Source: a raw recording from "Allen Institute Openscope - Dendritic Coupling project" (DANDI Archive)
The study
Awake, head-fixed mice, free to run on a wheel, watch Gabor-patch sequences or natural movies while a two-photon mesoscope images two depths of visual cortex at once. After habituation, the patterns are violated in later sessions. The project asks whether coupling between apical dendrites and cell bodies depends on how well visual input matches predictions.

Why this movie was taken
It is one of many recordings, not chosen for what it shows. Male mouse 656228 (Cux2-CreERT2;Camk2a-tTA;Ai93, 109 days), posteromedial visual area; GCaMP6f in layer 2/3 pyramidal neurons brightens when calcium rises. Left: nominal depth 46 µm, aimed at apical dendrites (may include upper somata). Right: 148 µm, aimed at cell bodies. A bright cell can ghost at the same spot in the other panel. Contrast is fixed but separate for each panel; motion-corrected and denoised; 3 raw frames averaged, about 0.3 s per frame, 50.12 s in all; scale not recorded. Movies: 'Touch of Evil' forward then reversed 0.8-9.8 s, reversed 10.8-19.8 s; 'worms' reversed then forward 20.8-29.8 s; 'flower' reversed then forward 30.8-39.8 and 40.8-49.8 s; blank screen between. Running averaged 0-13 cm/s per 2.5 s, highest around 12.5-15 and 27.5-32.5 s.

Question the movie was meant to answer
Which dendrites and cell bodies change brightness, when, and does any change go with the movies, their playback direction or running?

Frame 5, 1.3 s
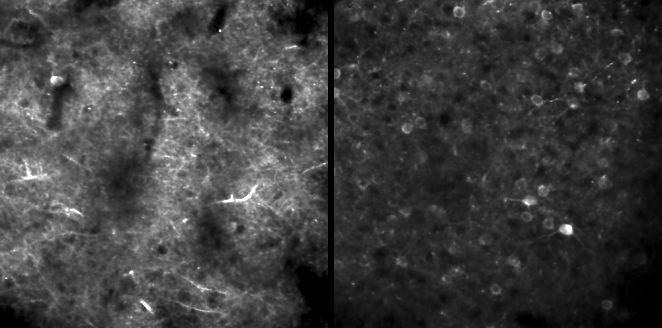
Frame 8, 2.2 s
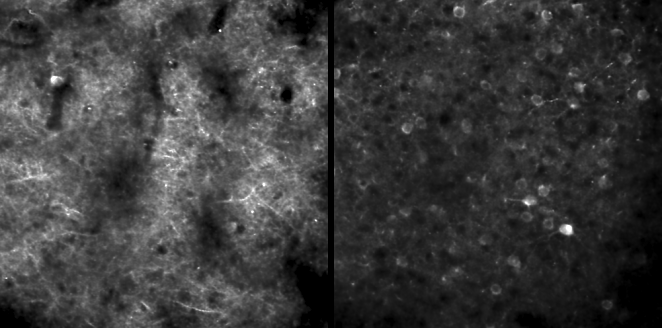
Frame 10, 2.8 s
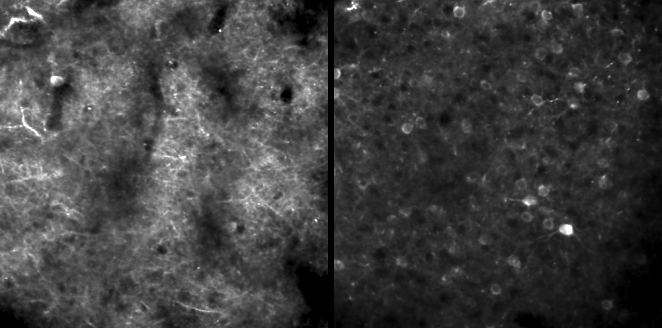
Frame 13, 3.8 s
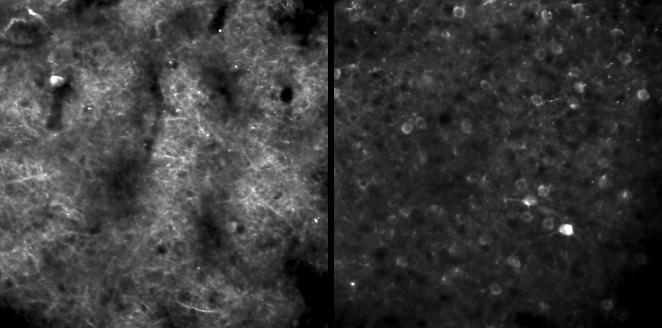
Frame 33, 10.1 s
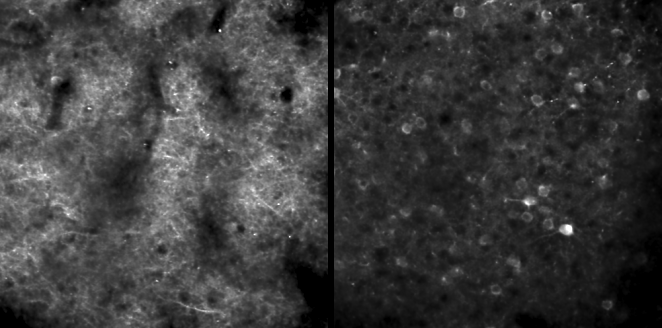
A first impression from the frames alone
One edge soma brightens 1.4-2.0 s after the start of all five clips, whatever the movie or direction. Seen: the cell brightens at about 2.5, 12.6, 22.7, 32.5-32.8 and weakly 41.9-42.2 s, across four different opening scenes and both playback directions, and is mostly dark in between apart from a further event at 24.6-24.9 s. The latency is too long for a simple onset response. Inference: it could be a delayed, content-independent signal that a clip has begun (context, arousal or recurrent feedback), or a roughly ten-second internal rhythm that happens to match the clip spacing. The last, weakest response is to the only clip shown twice in a row. The cell was picked out after the fact from about forty structures, so it is only a candidate. It also sits at the edge of the field, where a stereotyped body movement at clip onset could shift it into view.

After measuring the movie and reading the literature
One cell fires 2 s into every clip
In a 50-second recording, one nerve cell in a mouse's visual cortex lit up 1.4 to 2 seconds after each of five film clips began, whatever the film, but it did this after none of ten clips on two other days, so it is not a fixed 'a clip has started' signal.

What is missing comes first: only five of this session's clips are in the excerpt, every clip repeats at 10 s, and there are no pupil, face or film-frame data. Cause therefore stays untested, and the claim covers one soma.

Seen: a layer 2/3 soma in area PM, cut by the field edge, flashes at 2.66, 12.67, 22.72, 32.78 and 42.16 s, i.e. 1.9, 1.9, 1.9, 2.0 and 1.4 s into five of five clips, over three films and both starting directions. The last is weak, and two of its seven events fall elsewhere. The outline stays in place, residual shifts are at most 0.1 pixel, and seven of nine static patches stay below 3 SD. Static pixels are slightly disturbed at clips 1 and 4 but normal at the largest event, so motion is unlikely; true axial motion was not measured.

Chance is unlikely but not excluded. About 0.01 structures with four of five would be expected from random timing. In a cadence control, 8 of 38 multi-event structures in the clip movies repeat at 10.0 s, none at 7.0-9.5 or 10.5 s, and 0 of 4 in the clip-free movie. Some of the eight are correlated. Gap-shuffling (p 0.18) and circular shifts do not reject chance; both preserve ten-second gaps, so they are weak tests.

The proposed meaning, a generic 'clip has begun' signal, came out against in the test available: the same place-matched soma peaks at 1.4-2.0 s in none of ten clips on two other days. Identity is backed by a landmark in one of them, by registration only in the other. Two successive clips with the same label gave a strong, then a weak and earlier response; adaptation or state is inferred from that one pair.

In the session four days earlier a top-left dendrite fired 7.8-8.1 s into five of five clips with the mouse still; in the present session it fires at 2.3 s in two of five. Cycle-locking thus recurs in this animal with a session-dependent phase. Late visual drive, elapsed-time dynamics, entrainment and clip-evoked arousal remain open; coarse running does not explain it (r 0.01).

Processing: averaging three frames limits latency to about 0.3 s steps, and denoising could smear events, but neither would place them at clip onsets; display scaling was undone as far as 8-bit allows. Excerpting is the real risk: 50 s of about 65 min.

No paper on the dataset was found. Nearest opened work is PMC13496207 (elapsed time in the same area and layer). New here is a sparse late transient across different films with a shifting phase.

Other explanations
1. Coincidence after selection (about 0.18). For: one hand-picked cell, five clips, weak fifth event, 2 of 7 events elsewhere, 0 of 10 clips on other days, gap-shuffle p 0.18. Against: expected 0.01 structures; cadence control.
2. Clip-locked movement, arousal or eye response driving the cell (about 0.2, inside the locking hypothesis). For: left-side dendrites and a soma brighten with it or 0.2-0.4 s later at 2.8, 12.9 and 32.8-33.1 s; static-pixel disturbance at clips 1 and 4; running high in the 12.5-15 and 30-32.5 s bins. Against: running r 0.01; running 2-3 cm/s around the largest event (22.7 s); rec_15985018 shows locking in a still mouse. Pupil and face untested.
3. Internal rhythm near 10 s (about 0.1). For: session-dependent phase; the clip period is 10 s in every clip movie, so it cannot be fully separated. Against: cadence maximum at 10.0 s in four movies of two mice, none in the clip-free movie (only 4 eligible structures); this soma's extra events at 24.8 and 29.0 s.
4. Scene-content tuning (about 0.06). A 2 s latency in reversed playback mirrors about 7 s forward, and the forward-only session has dendrite events at 7.2-7.6 s. Against: clip 1 starts forward yet peaks at 1.9 s; rec_15985018 starts four of five clips reversed yet peaks near 8 s.
5. Motion into view (about 0.02). Shifts at or below 0.1 px; outline visible between events; static-pixel similarity normal at three of five peaks including the largest. Dips at clips 1 and 4 remain; true z not measured.

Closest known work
Nearest opened: PMC13496207. L2/3 excitatory cells in medial visual cortex (PM) and PPC; passive repeated audio-visual stimuli leave heterogeneous stimulus-evoked dynamics that encode elapsed time. Same: area, layer, passive repeated events, time since stimulus. Differs: 0.2-s stimuli, intervals of roughly 0.5-2.5 s, trial-averaged ramps. Left as new: a sparse transient late in 9-s films, repeated over three films, with a phase that changes between sessions.
PMC8397750 (opened at abstract and introduction): V1 cells answer one repeated natural movie with sparse episodes fixed in time, unstable in gain over weeks. Differs: same content each time, V1, timing stable.
PMC8397766 (not opened; abstract): V1 movie responses drift over sessions.
PMC5747522 (not opened; abstract): pigeon thalamic cells keep a rhythm entrained by periodic light.
PMC10860604 (opened): same programme, earlier dataset; no match.

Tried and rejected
Motion: rigid shifts, nine static patches, static-pixel z proxy; not supported, with dips at clips 1 and 4 noted. Running: r 0.01. Circular-shift and gap-shuffle nulls: not rejected (0.55; 0.18), judged weak because they keep 10-s gaps. Population autocorrelation: slight bump only. The soma's own dendrite: candidates (r 0.50-0.55) lack a clear 22.7 s event, no match claimed. Period scan of the soma: maximum 0.61 at 10.0 s, broad. Mirror-time content idea: fails on clip 1 and on rec_15985018.

